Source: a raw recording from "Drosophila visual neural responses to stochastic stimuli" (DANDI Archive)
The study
The authors image motion-detection neurons in the optic lobe of living fruit flies by two-photon microscopy during visual stimulation. They alter ion channel expression in single cell types to ask how input timing sets the speed tuning of the direction-selective T4 (light-edge) and T5 (dark-edge) cells. Mi4 is an inhibitory input to T4.

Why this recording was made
It is one of many, from a female with RNAi against the calcium channel cacophony in Mi4; other files include genetic controls. T4 and T5 express GCaMP6f, brighter when calcium rises. Left: fluorescence, fixed contrast. Right: dF/F against each pixel's 25th percentile in this clip, -34.9% (black) to +289.7% (white). The clip covers 0 to 59.69 s, raw frames 1-780 of 12762, four averaged per frame (about 0.31 s), taking the stated 13 Hz as correct (the series header says 3 Hz). Stimulus content and times, and spatial scale, are not stored. Frames were smoothed and appear already motion-corrected, so black margins, jumps and false edge signals are possible; stripes or uniform flicker are probably stray stimulus light. Bleaching is uncorrected; orientation may be rotated or mirrored. The excerpt was not chosen for its content and may be uneventful.

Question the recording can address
Does T4/T5 fluorescence change during this clip, and if so, where and when?

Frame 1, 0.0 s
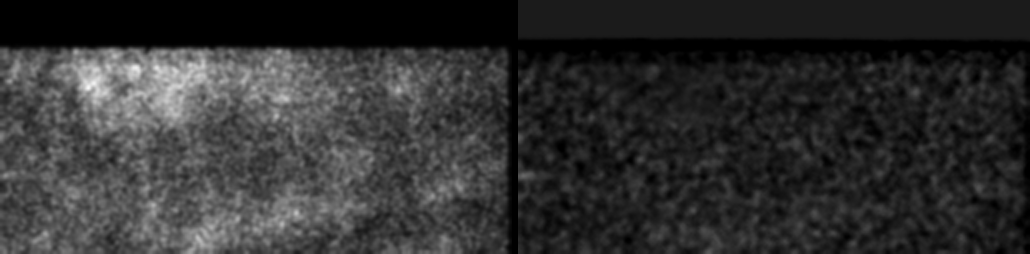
T4 and T5 neurons are the fly's first direction-selective cells: T4 responds to moving light edges and T5 to moving dark ones, and from other work their axons sort by preferred direction into four layers of the lobula plate (PMC7069908). T4 dendrites in the medulla compare inputs from neighbouring points in space that arrive with different timing. Fast excitation comes from Mi1 and Tm3, while slower GABAergic Mi4 inhibition on one flank helps suppress the non-preferred direction (PMC5435463, PMC7069908). Here RNAi in Mi4 targets cacophony, the presynaptic calcium channel that triggers transmitter release, so Mi4 output to T4 is probably weakened or altered in timing; T5 gets its main inputs elsewhere. Calcium entering active T4/T5 cells brightens GCaMP6f.

At the start, most of these neurons appear to be near resting calcium, with low, grainy dF/F. The exception is a faint rise in the middle of the fainter oblique band on the far side, which could be a few weakly active processes or slight displacement of the band. Raw fluorescence is uneven, with a brighter patch near one tissue edge, but that patch has no dF/F counterpart, so it most likely reflects denser GCaMP-filled processes, probably axon terminals, rather than stronger activity. The layers cannot be assigned from this frame.

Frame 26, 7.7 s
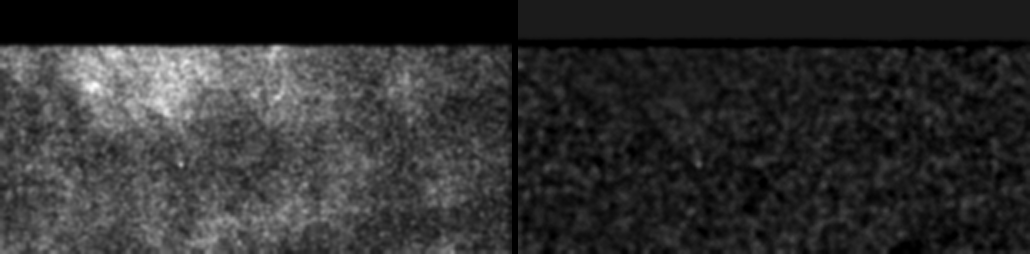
T4 and T5 are near baseline calcium for most of these 7.7 s, but a weak response probably runs through the first second. The faint rise in the oblique band persists at 0.3 s and lies farther along the band, toward the far side, by 0.6 s, then is lost by about 1.2 s. Neighbouring processes taking in calcium in turn would look like this, although the rise is only about a fifth to a quarter of the local brightness and the image settles slightly at the same time, so displacement may contribute.

After that no patch or layer brightens and then decays, as it would if a group of terminals responded together to a moving edge. The bright patch near the tissue edge keeps its place and rough outline while its fine speckle changes, which fits a fixed, dense bundle of GCaMP-filled processes. Steady calcium would be absorbed into each pixel's own baseline, so low dF/F rules out a change here, not tonic activity. A pinpoint spot in the dimmer neuropil at 7.7 s could be calcium in a single small process, but one isolated appearance is just as likely to be noise.

The quiet probably means that no effective motion stimulus is crossing this part of the visual map, so it says nothing about how weakened Mi4 release affects T4.

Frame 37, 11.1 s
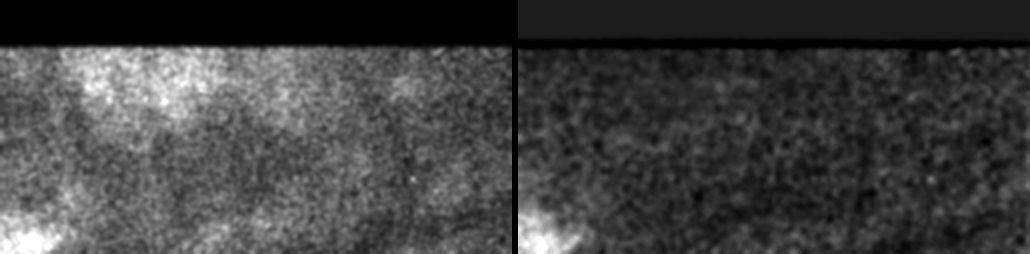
A local group of T4 and/or T5 processes becomes active while the visual stimulus is probably brightening. From about 8.6 s the whole field gains light, by the same absolute amount over dim and densely labelled neuropil. Calcium would lift the densely labelled processes more, and other flies in this dataset show the same rise at the same time, even outside their tissue, so this is stray stimulus light rather than T4/T5 activity.

On top of it, GCaMP6f in one corner, across the neuropil from the resting bright patch, begins to rise at 10.8 s and brightens strongly by 11.1 s, adding nearly as much again as its local baseline. The bright patch does not rise beyond the stray light, so the responding processes are a different set. A rise this fast suits voltage-gated calcium entry in depolarised cells. A light edge reaching this part of the visual map would excite T4 first, so T4 is the likelier source, but the signal itself does not separate T4 from T5 and the field cuts the group off.

The weaker dF/F halo could be less active neighbours or out-of-focus light. The patch is far too bright and local to be stray light. The pinpoint at 7.7 s was gone by 8.3 s, so it was probably noise.

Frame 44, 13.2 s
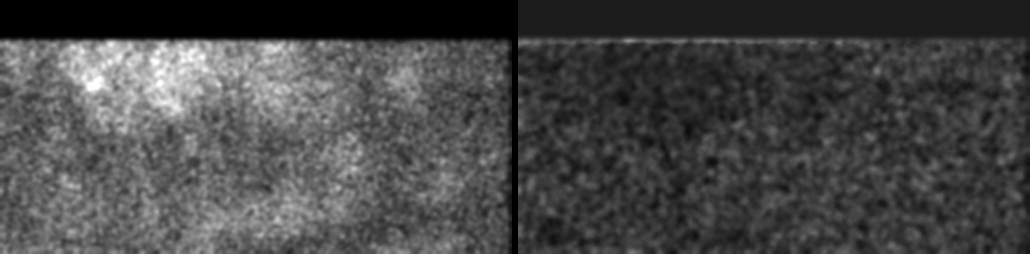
T4 and/or T5 activity passes from the corner to neighbouring processes along the cut border. The corner's calcium signal falls to about a third by 11.7 s and is gone at 12.0 s, when a second group near the middle of that border brightens. By 12.9 s a weaker rise sits farther along the oblique band, toward the side opposite the corner. Neighbouring terminals serve neighbouring points in space, so an edge crossing the visual map would excite them in this order, each group clearing its calcium as the next rises. The corner's fall over about 0.6 to 0.9 s is compatible with pumps, exchangers and buffers removing calcium, with GCaMP6f's own unbinding slowing the signal.

The stray stimulus light keeps rising over the whole field and levels off near 13 s, which suits a light edge or bright pattern sweeping in, and so a T4 response; this remains an inference. The image jumps at 12.0 s, but the margin and the densely labelled patch jump together, as an alignment error would make them, and by far less than the distance between the active sites. That patch still shows no rise of its own. One passage cannot show whether Mi4 knockdown altered the response.

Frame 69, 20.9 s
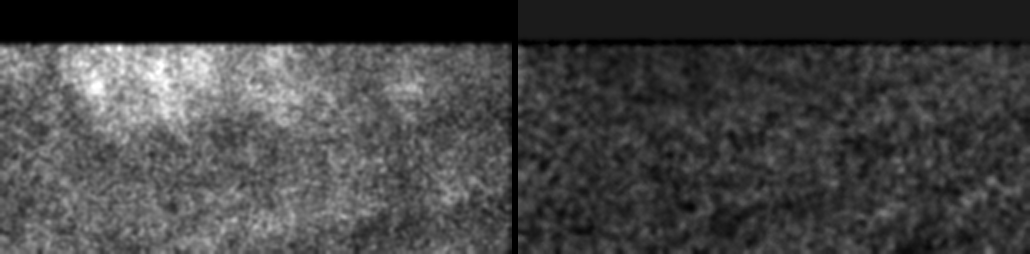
The weak wave of T4 and/or T5 activity reaches the far side of the neuropil and then stops. From 13.2 to 14.8 s small rises appear in turn farther along, including a spot deeper in the tissue around 13.8 s and a group near the side border, opposite the first corner, at 14.2 to 14.8 s. Each is much weaker than the corner response at 11.1 s. The active site has therefore crossed the visible map in about 4 s, as a moving edge would drive it. No further local response stands out by about 16 s, or from then to 20.5 s, and the corner shows no rebound.

The dF/F stays about 30% higher over the whole neuropil than before the stimulus light came on, but steadily and regardless of labelling density, so this is held stimulus light, not tonic calcium. The cells seem to follow the passing edge rather than the bright screen that remains, as expected of motion detectors.

Faint oblique dF/F streaks near the dim band at 20.9 s coincide with a jump of the image and are better explained by misalignment. A single pinpoint at 17.2 s is gone by 18.5 s and is probably noise. The effect of Mi4 knockdown is not revealed.

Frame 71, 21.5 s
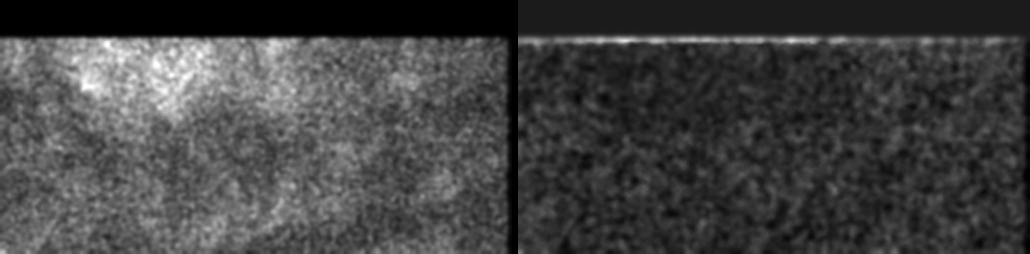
T4 and T5 show no new response over this 0.6 s, but the stimulus light is beginning to change: brightness starts to fall across the whole field, equally over dim and densely labelled neuropil. A darkening stimulus would favour T5 if a dark edge then crosses the map, but no process has responded yet.

The strongest dF/F signal is a thin, straight strip along the cut edge of the field, faint at 21.2 s and brighter and longer at 21.5 s, exactly where the image margin retreats. Pixels that were mostly blank in their baseline now contain GCaMP-filled neuropil, so dF/F rises without calcium entry. Active terminals should instead brighten as a patch or layer extending into the tissue, as at 11.1 s, but dF/F below the strip stays low and grainy.

The densely labelled patch keeps its landmarks, and it shifts together with the margin. That is what a small alignment jump would do, so this brief shift is no evidence of movement by the fly. The oblique streaks of 20.9 s do not persist, which supports misalignment or noise. Mi4's influence on T4 remains untested here.

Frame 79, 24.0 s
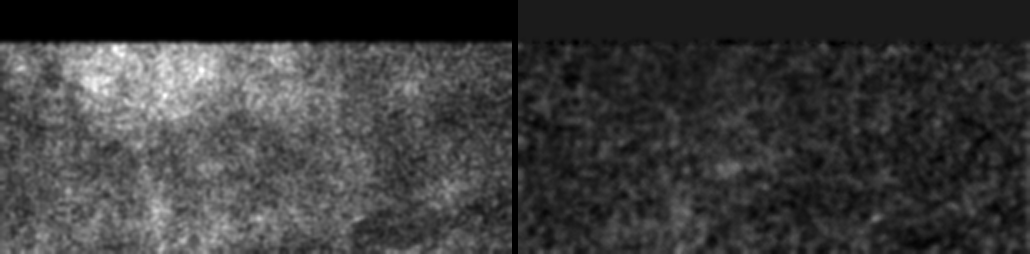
T4 and/or T5 activity is crossing the neuropil again, weakly, as the stimulus light fades. The field-wide stray light has dropped by more than half from its plateau by 23.1 s. At that time a faint calcium rise appears along the side border near the corner that responded at 11.1 s; it fills the corner at 23.4 s, spreads along the cut border at 23.7 s and reaches a streak and a small patch farther toward the middle by 24.0 s. These haze-like signals form one ordered progression in the same direction as the 11.1 s passage, so neighbouring processes are probably being driven in turn.

In the corner the rise is under a third of the 11.1 s response. Falling light suggests a dark edge, which would favour T5, with T4 contributing little; but luminance alone does not identify the cell type. A different balance of excited subtypes could also explain the weaker signal.

The bright strip along the cut edge still follows the image margin and reflects exposed tissue, not active terminals. The densely labelled patch shows no rise beyond the noise.

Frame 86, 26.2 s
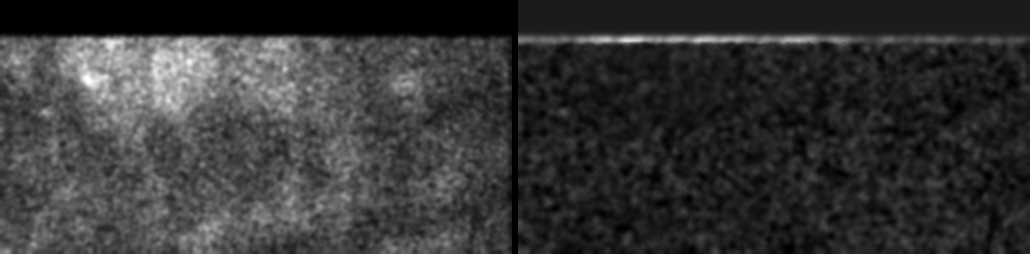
The weak wave of T4 and/or T5 activity continues along the oblique band and fades. A faint rise lies just short of mid-border at 24.3 s, somewhat past it at 24.6 and 24.9 s, and only doubtfully beyond that at 25.2 s; the processes that rose at 24.0 s clear within about 0.6 s. The steady direction and pace, similar to the passage that began at 11.1 s, favour an edge moving over the visual map rather than noise or a change of focus.

The stray stimulus light keeps falling and is close to its low level by 26.2 s. A dark edge exciting T5 would fit, and a bright stimulus simply leaving would look much the same.

From 25.2 s the dF/F strip returns along the cut edge as the margin retreats, again fitting newly exposed neuropil. The densely labelled patch separates into a compact bright spot and a rounded neighbouring lobe, but neither rises in dF/F. They are probably clusters of GCaMP-filled processes, perhaps terminals, rather than cells becoming active.

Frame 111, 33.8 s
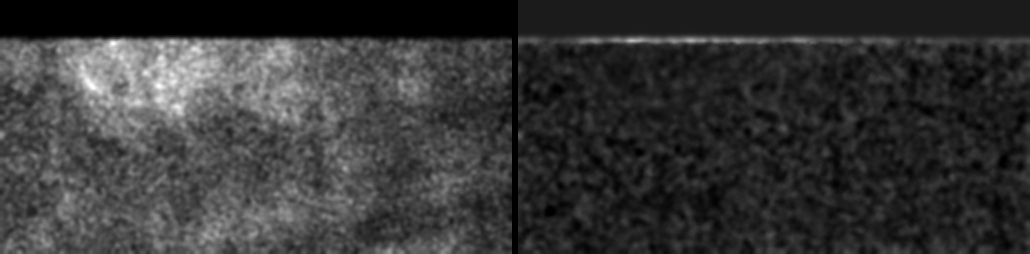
A few T4 and/or T5 processes on the far side respond weakly twice. The first rise, at 26.8 s near the side border, lies where the wave that crossed the band around 24 s would arrive and probably ends it. T4/T5 then stay at baseline while the stimulus light is low.

At 32.3 s a new faint rise appears at the far corner and along the side border, continues at 32.6 s and is gone by 33.8 s. This time it coincides with the first return of stimulus light, which begins to climb across the field at about 32.6 s and is still rising at 33.8 s. An edge entering the visual map from this side could excite these processes first. Both rises are far weaker than at 11.1 s, and no clear spread toward the middle can yet be followed above the noise.

The edge strip thickens and thins with the image margin, so it reports exposed tissue and alignment, not activity. The densely labelled patch's spot and lobe merge, then form an arc around a dimmer centre by 33.8 s, without a dF/F rise, probably the same processes sectioned slightly differently or grain. The knockdown's effect remains untested.

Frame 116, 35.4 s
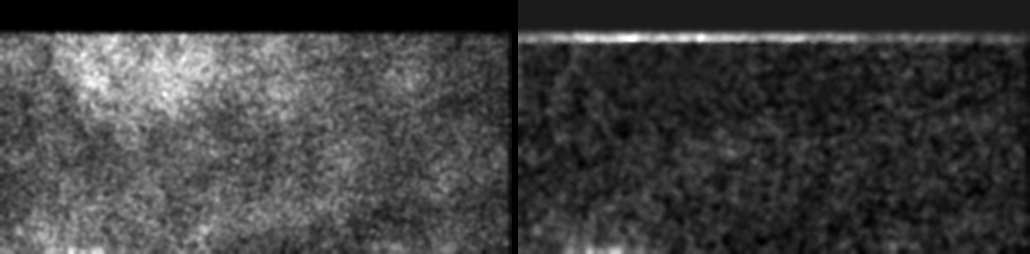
T4 and/or T5 activity is probably crossing the map in the opposite direction to the earlier passages. The far-side processes had faded by 33.8 s, and nothing between there and the first corner clearly exceeds the noise. A small raw bright mark near the cut border appears at 35.1 s, and by 35.4 s a cluster with a weaker halo stands out along that border, short of the corner that responded at 11.1 s. An edge that entered the view from the far side could be reaching this part now, with the processes in between too weakly driven to see. Depolarised terminals admitting calcium could brighten this fast.

The stray stimulus light has been climbing throughout and is about half way up by 35.4 s. That again suggests a light edge and therefore T4, without proving it.

The edge strip thickens and a side margin opens at 35.4 s, but the labelled tissue shifts by far less than the width of the cluster, and the same amount at other times brings no such signal. Neuropil drawn in from beyond the border is therefore a poor explanation. The densely labelled patch shows no activation of its own.

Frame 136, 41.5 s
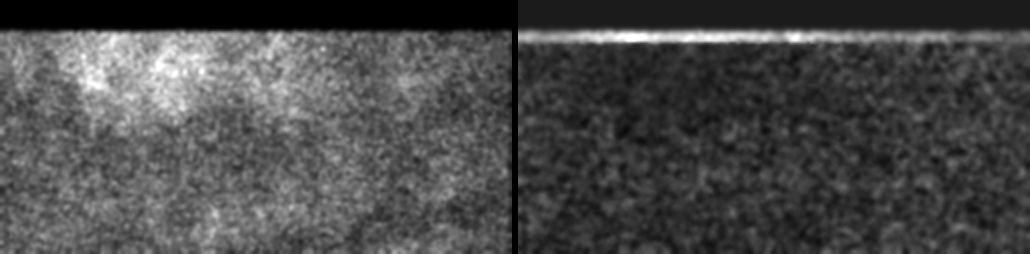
The border T4 and/or T5 processes become more active before they recover. At 35.7 s the brightening reaches its peak, nearer the corner than at 35.4 s and clearly stronger, then about halves by 36.0 s. A smaller site at the side border next to the corner stays raised from 36.6 to 37.5 s and is gone by 38.5 s. The activity has thus moved on into the corner, the reverse of the order seen from 11.1 to 12.9 s, as when an edge crosses the visual map the other way. The longer-lasting site may hold several processes driven in succession, or calcium that clears slowly there.

The stray stimulus light finishes rising at about 38 s and then stays high. With that bright level held, T4/T5 remain quiet to 41.5 s: dF/F is raised evenly over the neuropil but no site brightens locally. The transients therefore belong with the change of light, not with its level, which suits motion-sensitive cells.

The edge strip is about as thick at 39.4 and 41.5 s as at 37.5 s while the corner stays dark, so that displacement does not produce the signal. A faint thin process near 40.6 s is too weak to interpret. The densely labelled patch stays near baseline.

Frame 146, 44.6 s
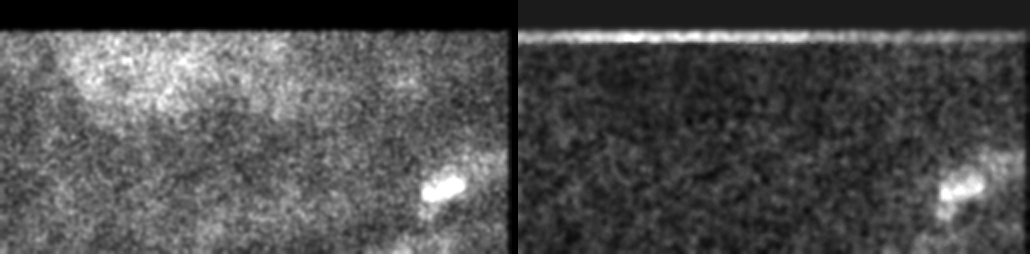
A compact group of T4 and/or T5 processes has probably become active, and this is the most convincing response so far. Calcium stays at baseline through 44.0 s, then by 44.6 s GCaMP6f brightens strongly in an elongated cluster on the far side from the densely labelled patch. A small lobe lies at one end, and a weaker signal runs obliquely to the side border. Depolarised terminals or neurites opening voltage-gated calcium channels could produce this. The oblique arrangement roughly follows the dim band there, so the active processes may share a layer, though its identity is unknown.

Unlike the earlier border signals, this cluster lies well inside the tissue. The side margin widens only slightly, while the edge strip and densely labelled patch barely change, so neuropil sliding in sideways explains it poorly. A brief depth shift bringing bright processes into focus remains possible. A fainter rise at the nearby cut border could be a second active group. Neither the trigger nor Mi4's contribution can be read from this event.

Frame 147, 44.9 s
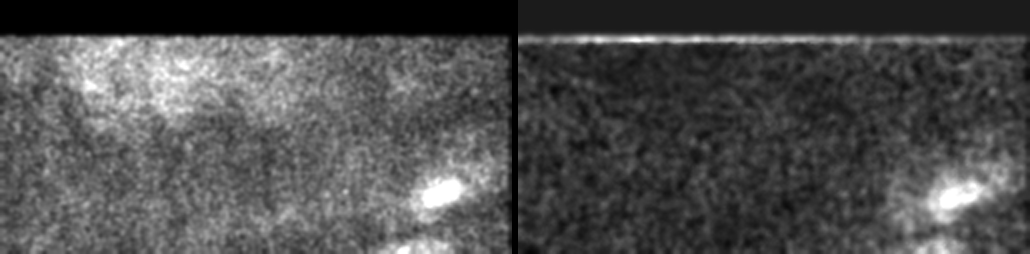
The T4 and/or T5 processes that lit up at 44.6 s remain active, and the calcium signal probably now involves more of the local neuropil. The cluster's saturated core becomes fuller and its earlier separate bright points merge, while a broader dF/F halo forms around it. Continued calcium entry, or calcium still binding GCaMP6f, could produce this over 0.3 s, though saturation hides the peak, and some of the halo may be out-of-focus light.

The second group at the cut border strengthens clearly in raw fluorescence and more modestly in dF/F, supporting a second active set of processes. The cluster itself shifts slightly toward that border as the opposite margin advances, which should push labelled tissue out of view rather than draw it in, so in-plane drift explains this rise poorly. A depth change remains possible, but the densely labelled patch stays recognisable without a dF/F rise. Whether one stimulus drove both groups is unknown.

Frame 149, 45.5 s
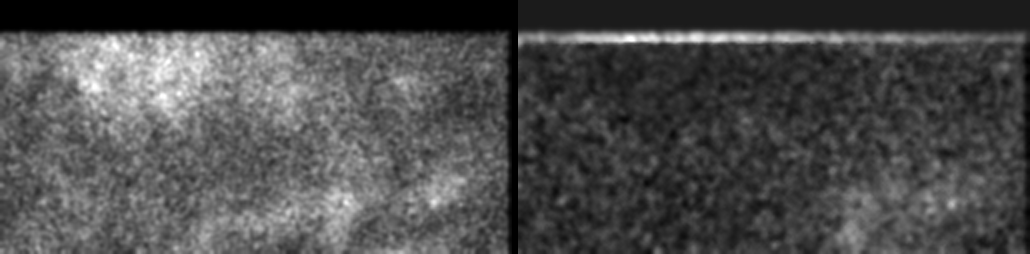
The active T4 and/or T5 processes are returning toward baseline, so their calcium signal was a transient of roughly a second. GCaMP6f in the cluster loses its saturated core by 45.2 s while keeping its position and elongated outline, then falls to about a third of its peak by 45.5 s. Dimming in place fits calcium clearance and GCaMP6f unbinding after the drive ended. The border group fades alongside it, so the two probably shared a drive.

As they fade, a neighbouring stretch of the oblique band, on the side nearer the middle of the neuropil, brightens in both signals at 45.2 s and is stronger at 45.5 s, adding about half of its resting brightness. Activity is probably passing to adjacent processes, as when an edge crosses the visual map. The image shifts only slightly between these moments, and a shift of that size cannot carry the bright site this far along the band. A depth change could bring the band into focus, but it would not readily dim one stretch and brighten the next in order.

The stimulus light is still near its high level, so any darkening of the screen has barely begun.

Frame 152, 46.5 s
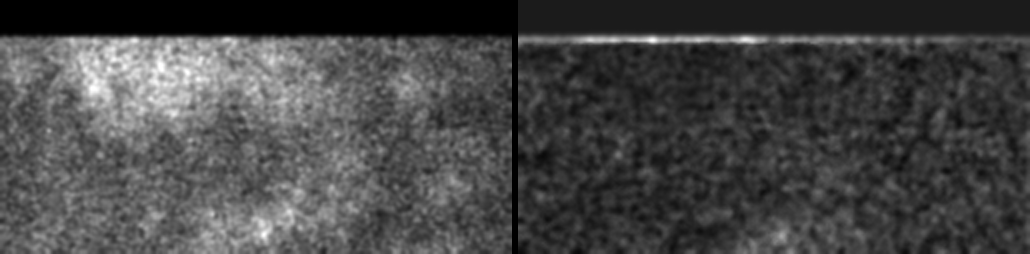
The T4 and/or T5 processes that responded at 44.6 s finish returning to baseline while activity passes to neighbours along the oblique band. The old cluster's haze is faint at 45.8 s and lost by 46.2 s. Meanwhile the brightest stretch moves toward the middle of the neuropil, and by 46.5 s it sits beside the cut border as a small patch in both signals. As neighbouring terminals serve neighbouring points in space, an edge crossing the visual map would excite them in turn, each group's calcium clearing as the next rises. The direction is the reverse of the passage that began at 11.1 s.

The stray stimulus light begins to fall across the field from about 45.8 s. A dark edge sweeping over the screen, and hence T5, would fit this order, though the light trace does not identify the cells and the first responses came before the fall was measurable.

The bright site travels many times farther than the densely labelled patch, so in-plane displacement cannot account for it. The signal is weaker than at 44.6 s, and Mi4's effect cannot be inferred.

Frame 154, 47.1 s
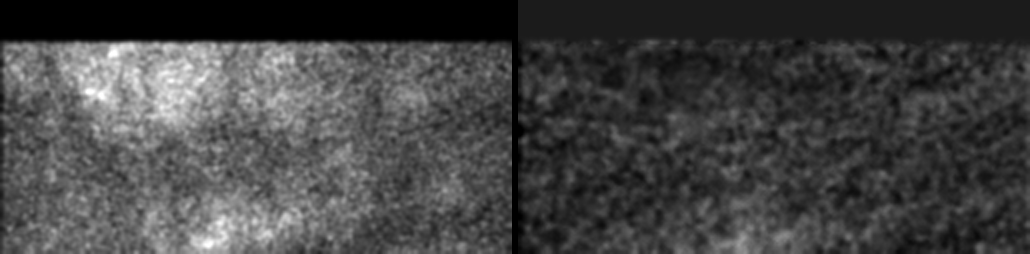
T4 and/or T5 activity continues to pass along the oblique band. The 46.5 s site becomes brighter at 46.8 s, and by 47.1 s the strongest rise lies next to it along the cut border, toward the densely labelled patch's side of the neuropil, while the first has dimmed by nearly half. This overlap fits neighbouring processes taking in calcium in turn, as the first group clears its own. Each site gains about half its resting brightness, well below the 44.6 s response, so fewer or more weakly driven processes probably contribute here.

The image jumps at 47.1 s: the edge strip nearly vanishes and a thin side margin opens. The densely labelled patch moves with the margin, as an alignment error would make it, and mostly across the direction in which the active site travels, so this shift does not create the step. A depth change is hard to exclude but would have to act on one stretch after another. The faint dF/F haze along that patch's inner border is probably its bright processes sliding over dimmer baseline pixels, not a response.

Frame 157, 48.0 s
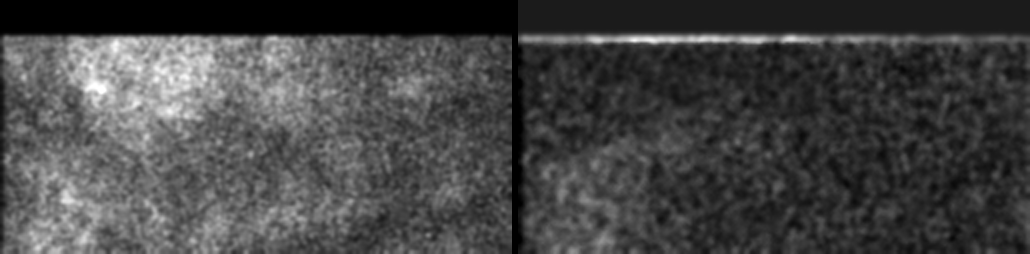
T4 and/or T5 activity keeps passing through the neuropil along the cut border, in the same direction as before. At 47.4 s a narrow streak beyond the 47.1 s site brightens strongly, probably a single process or a thin bundle, adding about three quarters of its resting brightness; it has about halved by 47.7 s. A broader rise then occupies the neuropil beyond it and extends deeper into the tissue near the corner by 48.0 s. Successive rise and decay fits an edge driving neighbouring points of the visual map, with each group's GCaMP6f signal clearing as the next rises. The spreading haze could be many processes weakly active, or out-of-focus light.

The corner that responded at 11.1 s is now active again, but late in the passage instead of first, because the activity is travelling the other way. That the same neuropil is reached from both sides suggests more than one directional subtype in view, or cells only partly selective.

The edge strip returns at 47.7 s with an alignment shift far smaller than the distance the activity covers. The densely labelled patch stays without a rise of its own, and nothing here isolates Mi4's contribution.

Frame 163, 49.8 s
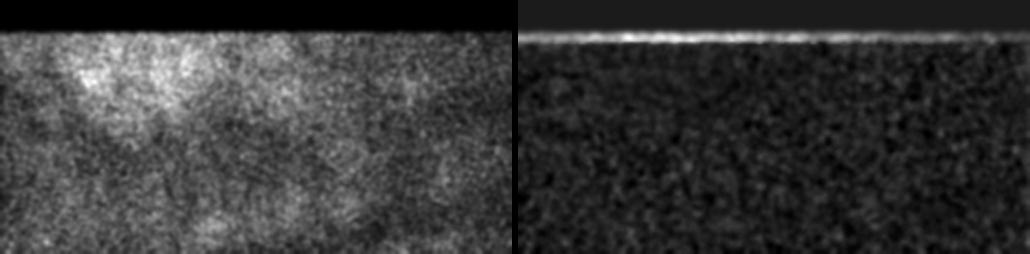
The last T4 and/or T5 processes in this sequence become briefly active, then calcium returns to baseline across the field. The diffuse corner rise of 48.0 s gives way at 48.3 s to a compact, elongated cluster farther along the side border, toward the densely labelled patch, in both raw fluorescence and dF/F. The cluster is weaker by 48.6 s, barely traceable at 48.9 s and close to the noise at 49.2 s. This fits one more local group taking in calcium and clearing it as an edge leaves the part of the visual map in view.

From 44.6 s, the active site has crossed most of the visible neuropil in under 4 s, while the densely labelled patch stays nearly in place without a dF/F rise. An image shift cannot move a signal across the field in this way.

The whole field also darkens steeply from 48.0 to 49.8 s, equally over dim and bright tissue, which is stray stimulus light falling and not calcium leaving the cells. It supports a dark edge having swept the screen, so T5 is the likelier source of this wave, but neither preferred direction nor Mi4's effect can be read from one passage.

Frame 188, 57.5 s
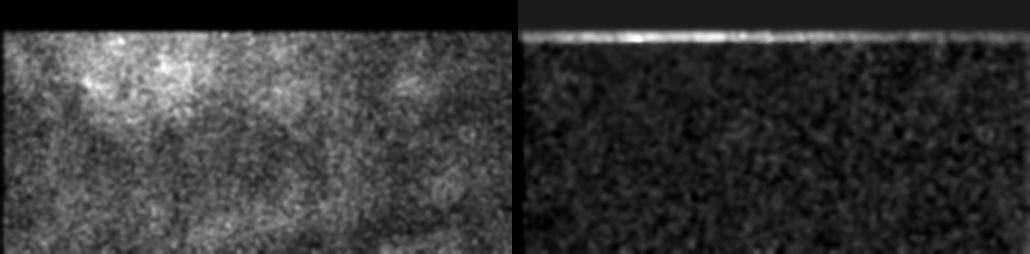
T4 and T5 stay near resting calcium after the 44.6-48.3 s sequence, with no rebound or sustained activity in the processes that responded. dF/F inside the tissue remains low and grainy in every frame from about 51 to 57 s, so no short transient comparable with the earlier ones is hidden here. The stray stimulus light is also low and steady until it starts to climb again just after 57 s. The cells are quiet on a held dark level, as they were on a held bright one, so they follow change or motion rather than brightness itself.

The quiet also helps interpret that sequence. The edge strip persists and a side margin opens by 56.3 s, yet no patch brightens. The oblique band and the dark gap beside it are distinct at 57.5 s, also without a dF/F rise. Modest displacement, or simply seeing the band more clearly, is therefore not enough to mimic those responses, which favours calcium entry.

The densely labelled patch only rearranges its bright spots, probably through grain or small changes of section. The effect of Mi4 knockdown remains untested.

